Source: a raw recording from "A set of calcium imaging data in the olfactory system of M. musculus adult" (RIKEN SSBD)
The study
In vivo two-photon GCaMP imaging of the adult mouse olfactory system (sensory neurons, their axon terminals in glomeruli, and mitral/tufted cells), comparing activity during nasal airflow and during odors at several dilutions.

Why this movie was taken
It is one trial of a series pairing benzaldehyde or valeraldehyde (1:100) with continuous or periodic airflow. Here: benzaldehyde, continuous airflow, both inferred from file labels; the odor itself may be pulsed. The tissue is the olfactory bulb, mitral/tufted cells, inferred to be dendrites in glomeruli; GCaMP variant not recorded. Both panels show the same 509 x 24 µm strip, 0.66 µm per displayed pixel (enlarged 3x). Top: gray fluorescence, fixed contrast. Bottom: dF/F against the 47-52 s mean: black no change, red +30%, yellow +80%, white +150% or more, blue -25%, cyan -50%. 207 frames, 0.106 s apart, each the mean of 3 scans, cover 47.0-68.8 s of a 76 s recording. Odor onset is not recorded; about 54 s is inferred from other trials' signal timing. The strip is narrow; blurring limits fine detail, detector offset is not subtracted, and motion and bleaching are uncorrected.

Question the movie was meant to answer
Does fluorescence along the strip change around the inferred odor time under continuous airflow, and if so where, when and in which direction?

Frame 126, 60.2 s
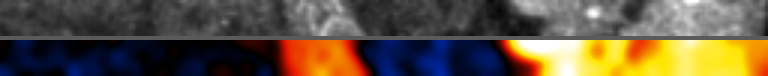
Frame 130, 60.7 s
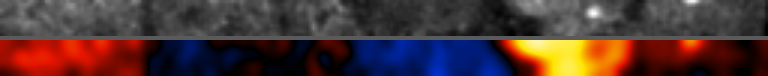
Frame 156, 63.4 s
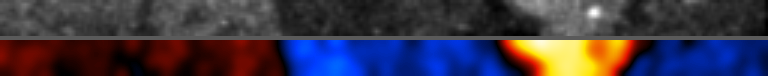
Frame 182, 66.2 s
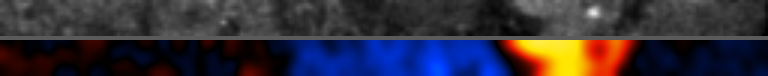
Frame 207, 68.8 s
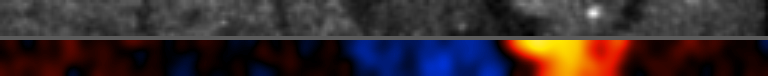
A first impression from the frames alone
Glomerulus-specific calcium elevation outlasting the bursts by more than eight seconds. Seen: the gap glomerulus holds about 90% after the bursts stop and is still near 55% at 68.8 s. Neighbours recorded in the same frames decayed from about 100% to near baseline in 0.3 s between bursts. Inference: slow GCaMP clearance is an unlikely sole cause, unless this glomerulus contains a differently labelled cell type. The state could be lingering benzaldehyde, a metabolite made in the mucosa acting on another receptor, or self-sustaining excitation. Mucosal enzymes are known to convert aldehydes such as benzaldehyde, so a late ligand is a concrete alternative not raised in the notes. Detector offset makes the true relative change in this dim glomerulus larger than displayed.

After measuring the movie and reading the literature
One odor-processing spot stays lit after odor stops
In three of three recordings with almond-like odor from one strip of mouse brain, one cluster of nerve-cell branches that is dim at rest followed each of about ten odor pulses and then stayed bright for at least eight seconds, while three neighboring clusters that also responded fell below their starting level.

Three things cannot be tested here: when odor truly left the nose, what the sensory terminals did, and whether a second strong odor would also leave this glomerulus active. The cause is therefore inference.

What is seen: a glomerulus almost dark at rest brightens with each of about ten benzaldehyde pulses and stays bright when they end. This holds in three of three benzaldehyde trials, under continuous and periodic airflow. After eight seconds 62-79% of the plateau remains. In each trial three neighbouring glomeruli that benzaldehyde had also driven fell below baseline. Two others did not; the leftmost rebounds after either odor. All come from one strip, apparently one animal.

Three valeraldehyde trials lack a comparable plateau, but this is a weak control: the glomerulus is little driven, and a small residue lasts for seconds in 116. Persistence may follow response strength rather than the odor. A thin structure at x 152-156 also outlasts valeraldehyde.

Movement is below half a pixel, and averaging three scans or smoothing cannot make an eight-second step. Mixing of two structures within the optical section could matter. The excerpt ends before recovery.

The first reader doubted slow indicator clearance. The same pixels lose about two thirds of their first response in 0.3 s, and fast and lasting components share a map (r 0.80-0.85). In the periodic trial the signal dips and climbs again over about a second, which decaying kernels did not reproduce. But this climb is clear in one of three trials. In the two continuous trials a delayed slow component matches the post-odor mean, and I did not model a slow compartment combined with an undershoot. I put ongoing activity at about 75%.

Retained benzaldehyde or slow receptor shut-off is my first choice among causes, at 30%. The small sniff-frequency ripple is weak support, since contamination is not excluded. A metabolite, the reader's suggestion, is supported by a first-response delay of 0.07-0.14 s relative to two neighbours, compatible with published values (PMC13684750), and opposed by deep modulation and little later lag. Central persistence is open; about 1.5 s is documented in slices (PMC12044044).

The nearest opened paper, PMC13066794, already reports mouse glomerular post-odor activity lasting 10-15 s, mainly as an inverted pattern. What remains here is one glomerulus that is not inverted, repeatable in three trials. The source paper was unavailable and may show it. I rate this a new case of a known kind. Imaging its sensory terminals with a photoionization trace would separate peripheral from central causes.

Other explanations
1. Slow GCaMP or calcium clearance in the same compartment, alone: about 5%. For: smooth decay. Against: fast falls in the same pixels, 3 of 3; re-rise, clear in 1 of 3.

2. A separate slow compartment or cell type mixed within the optical section: about 15%. For: additive models fit the post-odor mean in 2 of 3 trials; a thin structure at x 152-156 outlasts valeraldehyde for seconds in 116 and 117. Against: coinciding maps (r 0.80-0.85), although blur and a 24 µm strip weaken that test.

3. Odor still delivered or retained. Bulk delivery is unlikely: pulse-locked responses stop at about 60.5-61 s and three driven neighbours undershoot. Trace vapor or mucus-retained odorant reaching one receptor class remains open. Against simple sensitivity: the earliest, strongest responder (x 124-150) goes silent, unless it is adapted or blocked.

4. A metabolite. For: the first response in the continuous trials starts 0.07-0.09 s after x 222-250 and about 0.14 s after x 124-150, within the published 50-200 ms metabolite delay, though the frame interval is 0.106 s; the inter-pulse floor climbs during the train. Against: deep modulation by each pulse and a phase difference of only -20 to +5 ms from x 222-250 later in the train. My first draft underweighted the onset delay.

5. Motion, focus or light spread: about 5%. Shifts at most 0.35 pixel; spread cannot come from neighbours that are darkening.

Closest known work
Nearest opened: PMC13066794, mitral/tufted glomeruli, Thy1-GCaMP6f, awake mice. Same: odor-specific post-odor activity lasting 10-15 s after single 1 s odors. Different: the population OFF pattern is inverted relative to ON (as in three neighbours here), whereas this glomerulus responds ON and stays ON. What is left as new is that single exception with its kinetics, in one glomerulus; the paper's individual traces could not be viewed and may contain such cases.

PMC3761593 (Patterson et al. 2013; not openable; title seen in reference lists): odor representations 'persist as an odor afterimage'.

PMC13684750 (opened): aldehydes and esters converted to acids in nasal mucosa give delayed, weakly modulated responses reaching mitral/tufted output. Same: late ligand from an aldehyde. Different: no many-second plateau in the passages read.

PMC4735300 (opened): prolonged firing of fly receptor Or42b after certain brief odors. Different: insect.

PMC12044044 (opened): tufted-to-mitral excitation lasting about 1.5 s after a 1 ms stimulus. Different: shorter, slice.

PMC4219419 (opened): slow, diverse mitral dynamics. PMC3578271 (opened): juxtaglomerular OFF responses. PMC9352350 (opened): a glomerulus most sensitive to benzaldehyde.

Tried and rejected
Rejected as sole causes: motion, saturation, light spread.

Results against my reading: re-rise weak in 2 of 3 trials and absent in x 203-208 in both; delayed slow kernels fit the post-odor mean in 112 and 113; a small valeraldehyde residue in 116 and 117; first-response delay compatible with a metabolite; sniff-frequency peak in 113 without periodic flow; two undriven or weakly driven neighbours do not undershoot, and x 4-44 rebounds.

Inconclusive: sniff modulation at 62.3-68.8 s, because x 124-150 had resumed firing, so I used 61.2-63.6 s, a window chosen after seeing the data. Output of checks was truncated, so not every trial was read there.

Not runnable: the file after 68.8 s, stimulus timing, sensory terminals, enzyme block, other odors driving this glomerulus. One search was refused.

